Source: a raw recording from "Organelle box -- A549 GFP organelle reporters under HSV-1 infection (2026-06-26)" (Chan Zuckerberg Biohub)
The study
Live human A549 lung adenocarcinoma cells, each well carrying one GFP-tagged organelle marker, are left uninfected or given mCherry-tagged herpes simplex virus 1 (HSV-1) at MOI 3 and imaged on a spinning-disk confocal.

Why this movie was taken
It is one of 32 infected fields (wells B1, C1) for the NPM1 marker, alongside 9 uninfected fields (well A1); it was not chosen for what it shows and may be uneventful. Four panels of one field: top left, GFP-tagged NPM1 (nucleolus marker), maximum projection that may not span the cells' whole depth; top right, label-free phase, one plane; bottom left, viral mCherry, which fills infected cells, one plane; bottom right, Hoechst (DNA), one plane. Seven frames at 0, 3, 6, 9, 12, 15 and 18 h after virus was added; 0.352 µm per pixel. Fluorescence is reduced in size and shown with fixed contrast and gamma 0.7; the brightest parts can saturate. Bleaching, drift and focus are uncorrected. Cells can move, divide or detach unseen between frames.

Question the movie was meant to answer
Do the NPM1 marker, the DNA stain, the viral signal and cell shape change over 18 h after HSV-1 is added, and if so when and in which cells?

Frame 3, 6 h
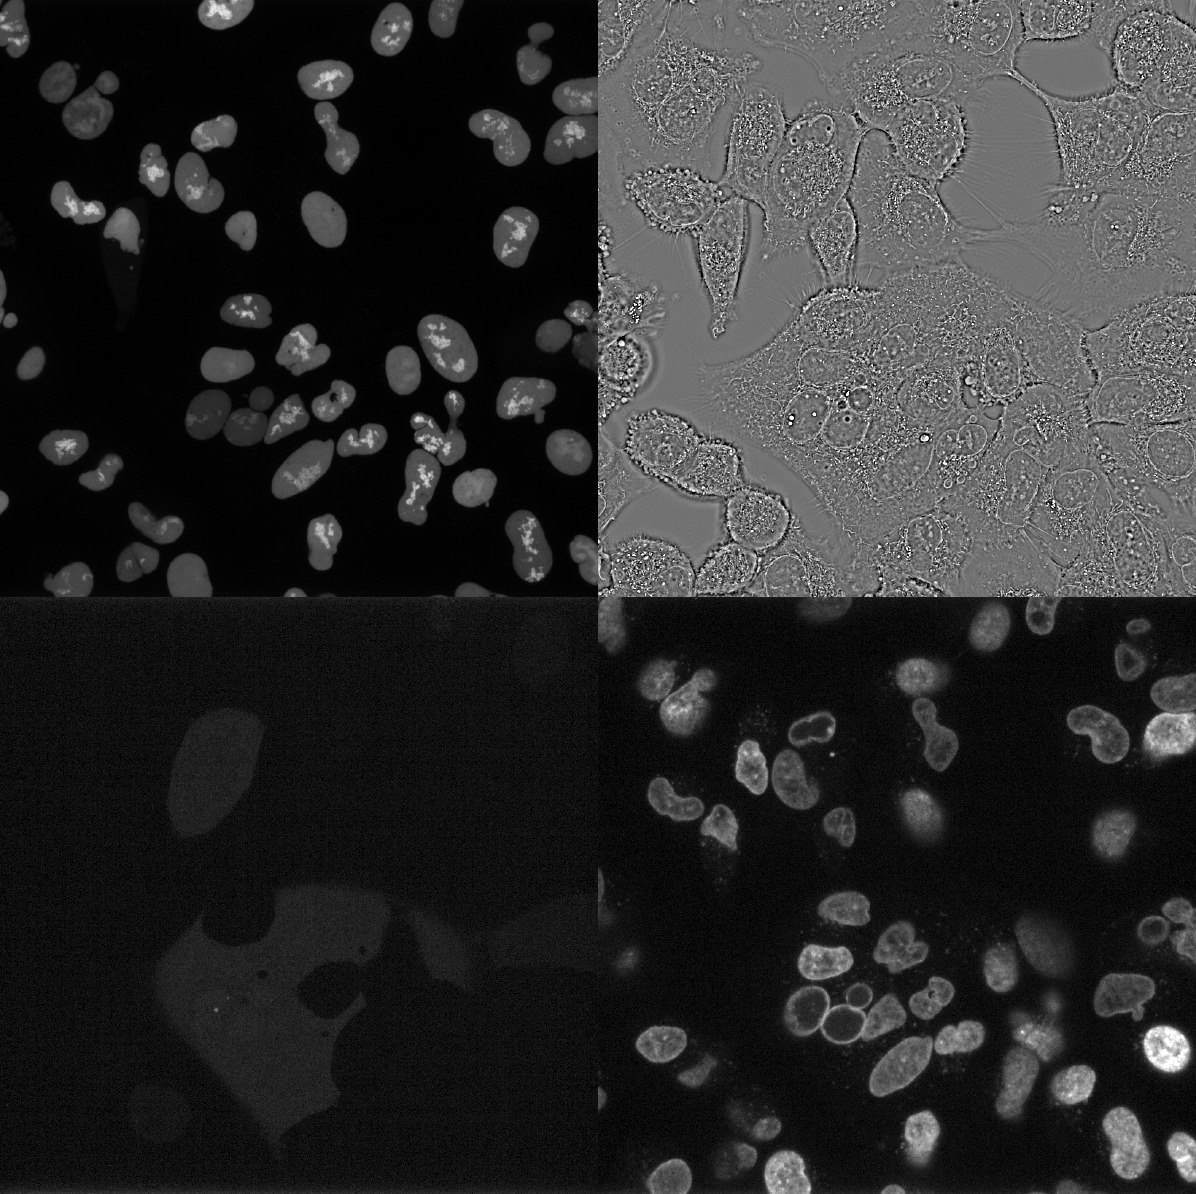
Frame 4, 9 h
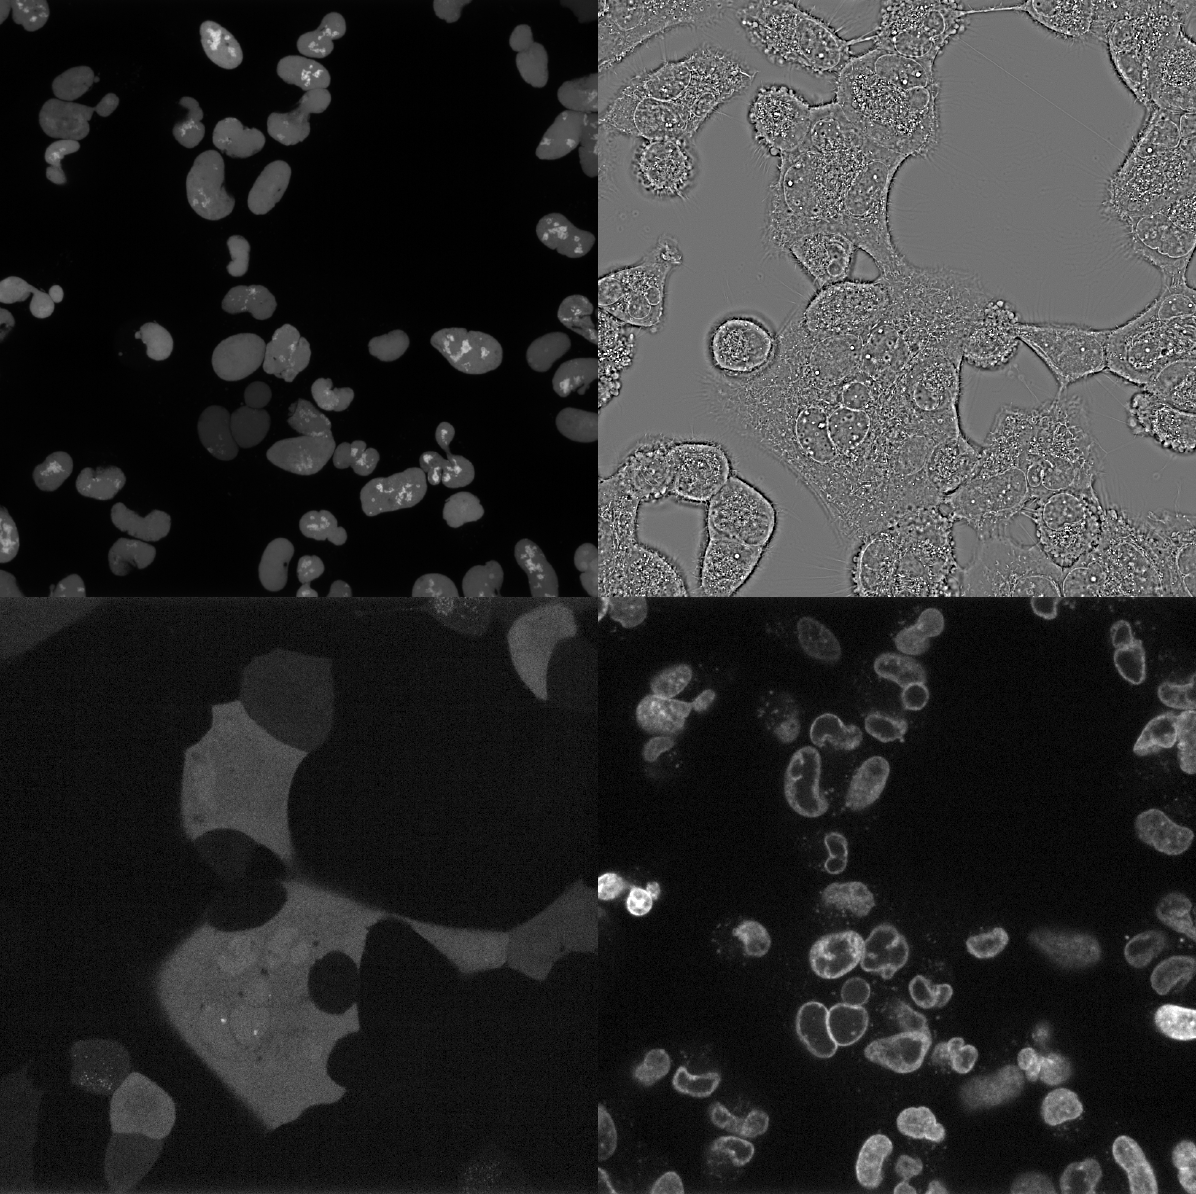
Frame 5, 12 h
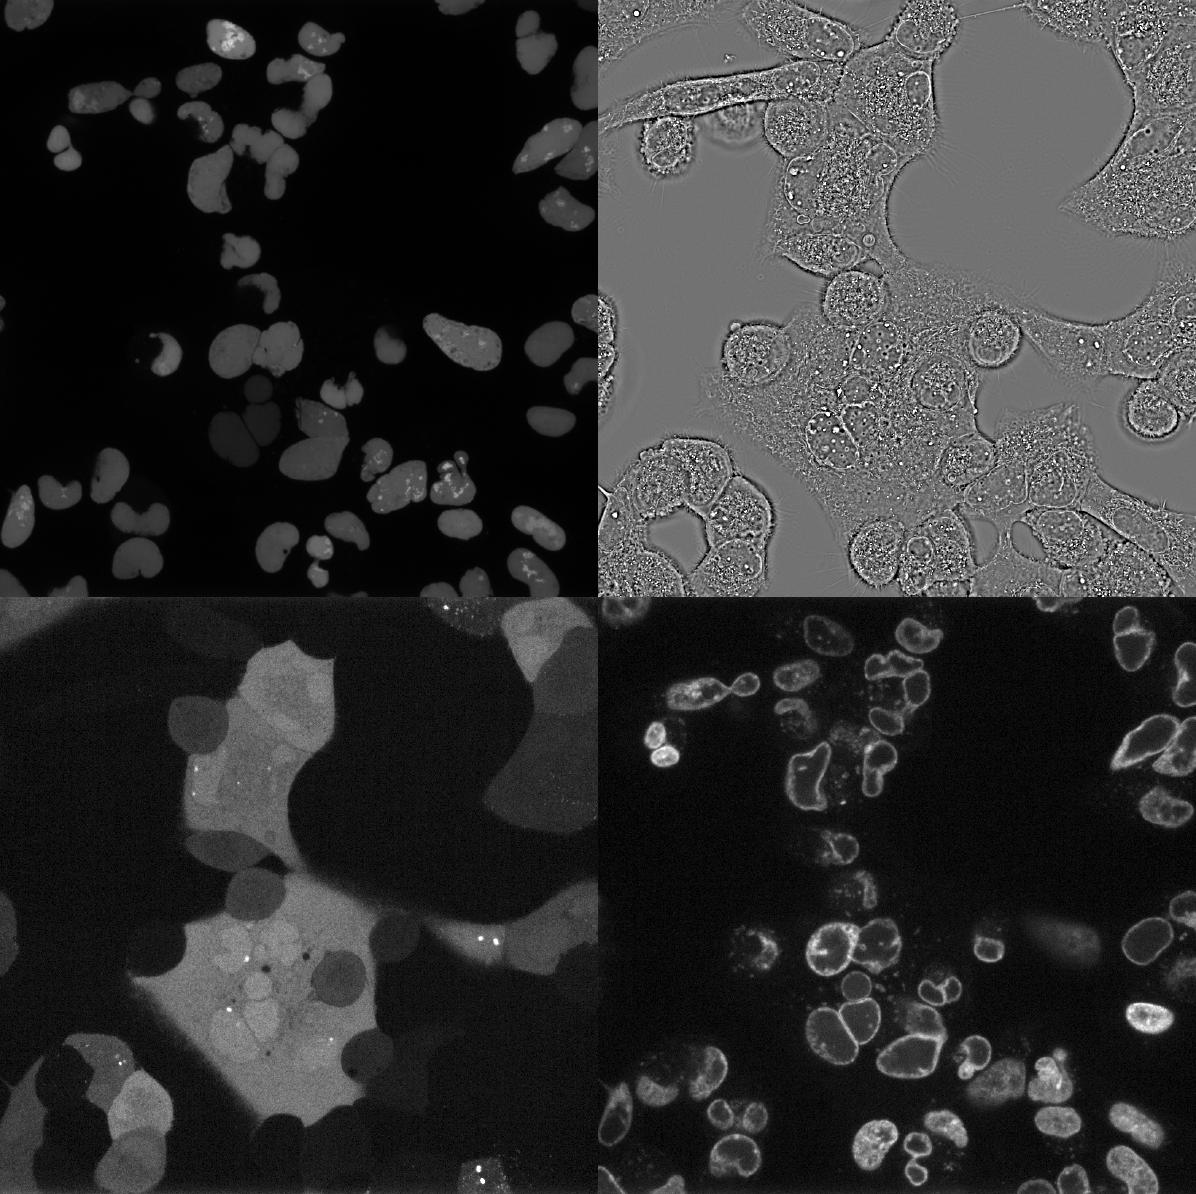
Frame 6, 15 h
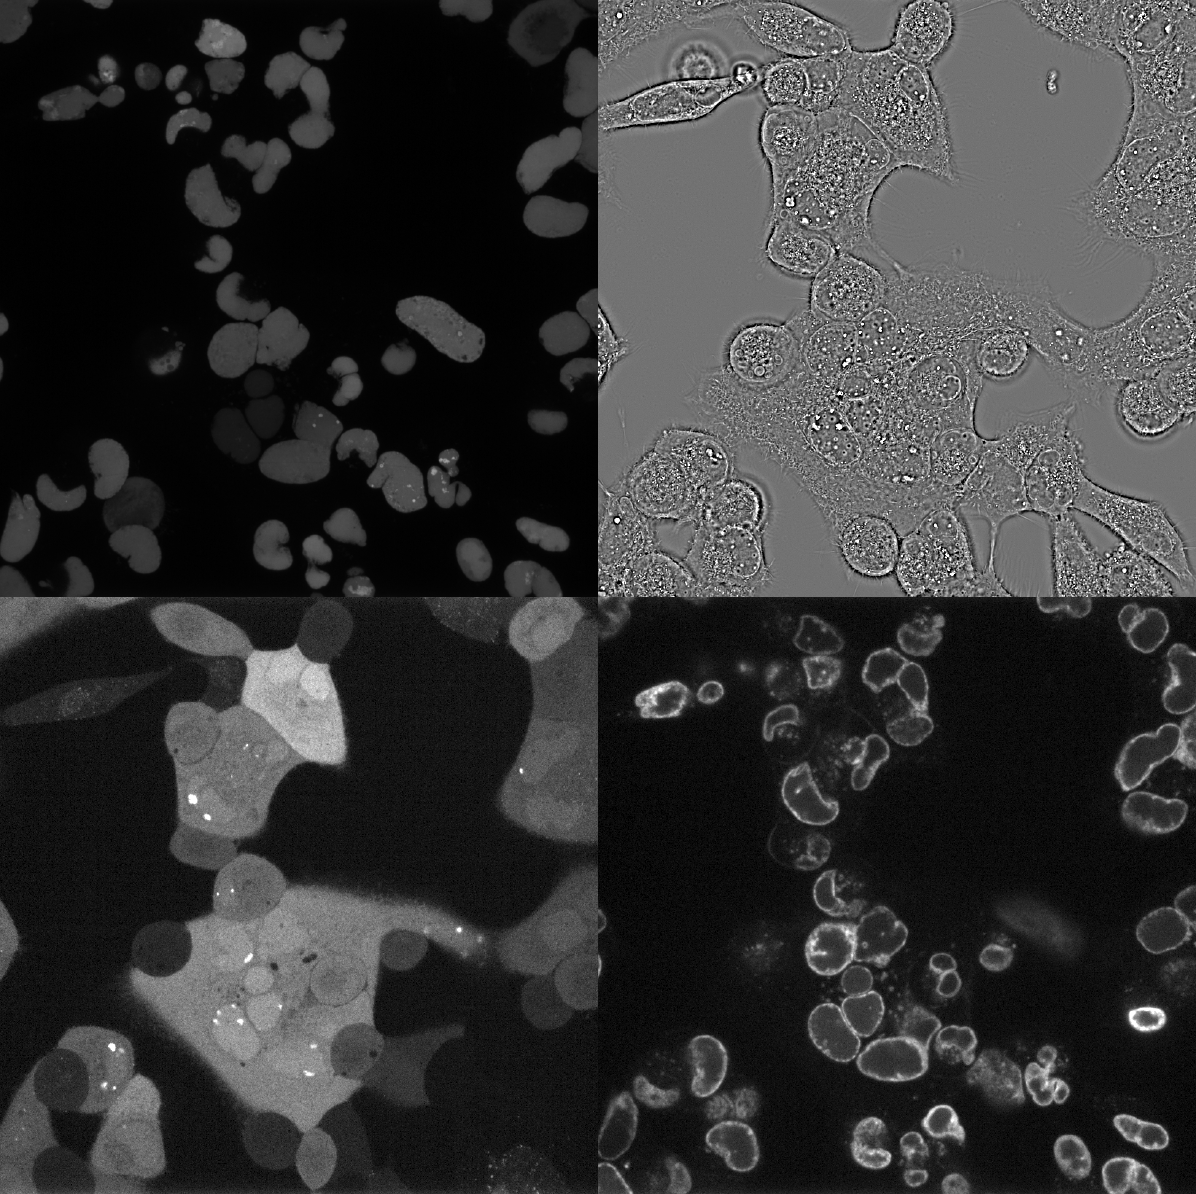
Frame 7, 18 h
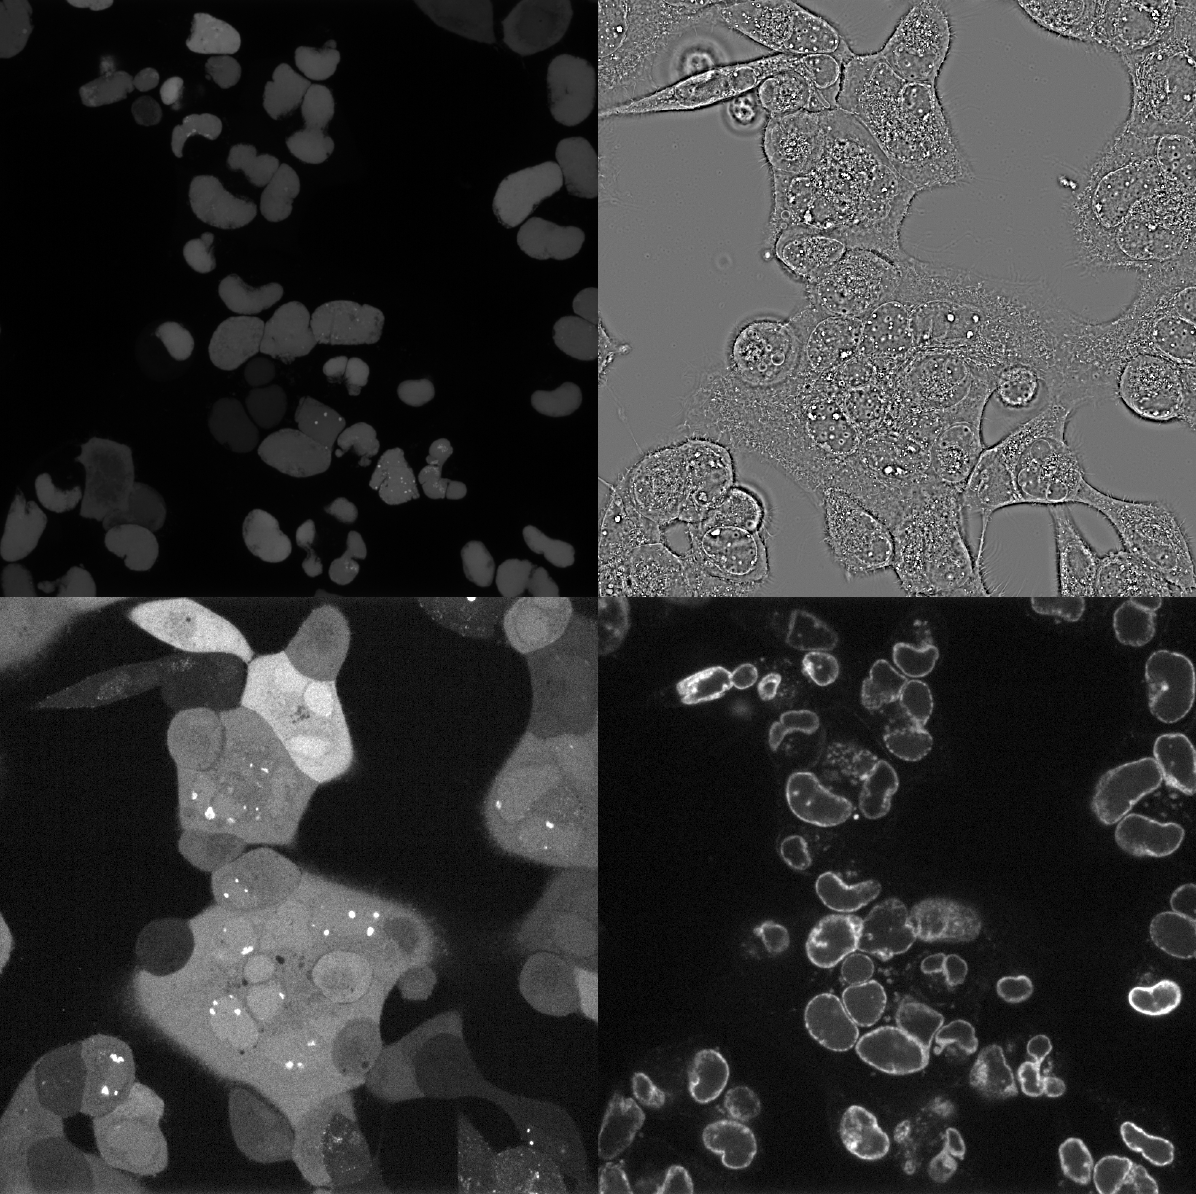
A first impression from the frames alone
Nuclei in one apparently shared cytoplasm keep different NPM1 levels for about 12 h. Seen: mCherry is nearly even around several nuclei from 6 h, yet the original cell's paired nuclei and micronucleus stay dimmer in NPM1 than their neighbours to 18 h, even after the nucleolar bodies disperse. Known: NPM1 exchanges quickly between nucleolus and nucleoplasm and can shuttle through the cytoplasm. Inference: if the cytoplasm is truly shared, nuclear export or re-import of NPM1 must be very limited in this infected syncytium, or the dim nuclei import it poorly. The dim nuclei act as a natural label of where they came from.

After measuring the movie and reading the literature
Fused infected cell keeps dim nuclei dim
In one group of cells apparently fused by herpes infection, three nuclei that began with little of a fluorescent nucleolar protein stayed dimmer than three brighter nuclei beside them for 12 hours, although why was not tested.

Needed tests that could not be run come first: a membrane marker to prove fusion, bleaching of one nucleus to measure exchange, and a virus-free fusion to ask whether infection matters. No other movie opened supplied a second dim-founder syncytium, so everything rests on one.

One founder cell, with two large nuclei and a micronucleus, carried little GFP-NPM1 before any viral signal: 81 and 92 in the large nuclei, against a field median of 208. By 6 h a faint mCherry signal fills an area holding these nuclei and brighter ones. At 9 h mCherry around six nuclei was 139-177, D being lowest, while hand-placed points on neighbours spanned 34-174. Profiles between nuclei contain dips that I cannot assign. Fusion is likely, not proved.

In this area 3 of 3 dim nuclei stayed below 3 of 3 bright nuclei at all five times from 6 to 18 h. The median ratio fell from 0.39 to 0.32 at 9 h and 0.23 at 18 h, and is 0.19-0.23 under other background and statistic choices. Nucleolar bodies in the dim nuclei dispersed by about 9-12 h, so nucleolar retention alone does not explain it. Going the other way, the ratio rose between 3 and 6 h, when fusion appears, and faint GFP around the dim nuclei rose slightly later. Some mixing is therefore possible.

Could the data handling produce this? Shared bleaching cancels in a ratio, and neither saturation from 6 h nor clipping is large. The GFP maximum projection cannot give amounts, and swelling could dilute dim nuclei; that could exaggerate the widening, but hardly a four-fold difference. Three-hour gaps leave identities inferred from position.

If all nuclei lost signal alike, a 24 h half-exchange should give 0.43-0.46 at 18 h. But the dim nuclei lose more (retention 0.48-0.50 against 0.66-0.75), and a dim-specific factor of 0.52 would hide such exchange. Limited exchange is the simplest reading, about 60%, not a measurement. Nucleus C, intermediate, kept 0.58.

Of three other infected movies, none gives a clear repeat. The one I first counted, C_1_9, has fairly similar large nuclei after segmentation, 81-103 at 18 h.

The nearest paper opened reports that wild-type NPM is inefficiently exported in uninfected cells, which makes the result less surprising than the first reader supposed. HSV-1 dispersal of NPM1 and syncytium formation are known. What remains new is one example of unequal NPM1 persisting in an apparent HSV-1 syncytium; its cause is untested.

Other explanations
1. Real exchange masked by faster loss, poor import or poor retention in the dim, earliest-marginated nuclei: about 22%. For: retention 0.48-0.50 vs 0.66-0.75; DNA margination visible at 3 h. Against: dimness predates visible infection; needs a second, nucleus-specific process. Their mCherry uptake does not test NPM1 import, since mCherry is small and may enter passively.
2. Separate apposed cells with similar mCherry: about 12%. For: no membrane marker, one mCherry plane, D about 20% lower at 9 h, dips in profiles. Against: broadly level mCherry around six nuclei while overlying cells have sharp edges.
3. Projection, depth or display artefact: about 6%. For: swelling in height could dilute dim nuclei and help widen the gap. Against: a 4-5-fold difference with no saturation from 6 h and little clipping, stable under background choice.

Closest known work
Nearest opened: PMC4474691 (passages). Same: wild-type NPM is reported as weakly, inefficiently exported by CRM1, which would give slow exchange. Differs: uninfected cells with CRM1 overexpression; no syncytium and no nucleus-to-nucleus levels over time. Left as new: persistence of unequal NPM1 levels in one apparent HSV-1 syncytium after nucleolar dispersal.
PMC10535440 (passages): HSV-1 UL24 redistributes B23 (NPM1); UL24 mutants form syncytia. Differs: no exchange between nuclei.
PMC3519632 (passages): B23 described as shuttling; HIV Rev context.
PMC3019417 (search opening only): B23 redistribution in HSV-1.
PMC7732842 (search opening only): nuclei in one muscle fibre differ in RNA; different system.
Borer et al. 1989 not opened; known through citations.

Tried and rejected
- C_1_9 as a repeat: withdrawn. Two hand-placed points (89, 160) suggested it; segmentation gives 81-103 for the large nuclei.
- Calling the exchange limit firm: withdrawn, because nucleus-specific loss can hide exchange.
- mCherry uptake as evidence of normal NPM1 import: rejected, small protein.
- Integrated GFP as amount: rejected, maximum projection.
- Equalisation of A, B, M between 6 and 9 h as local exchange: not decisive, since projected nucleoli inflate the earlier means.
- Nuclei C (overlying cell) and G (uncertain link between 15 and 18 h): left out of averages, C reported.

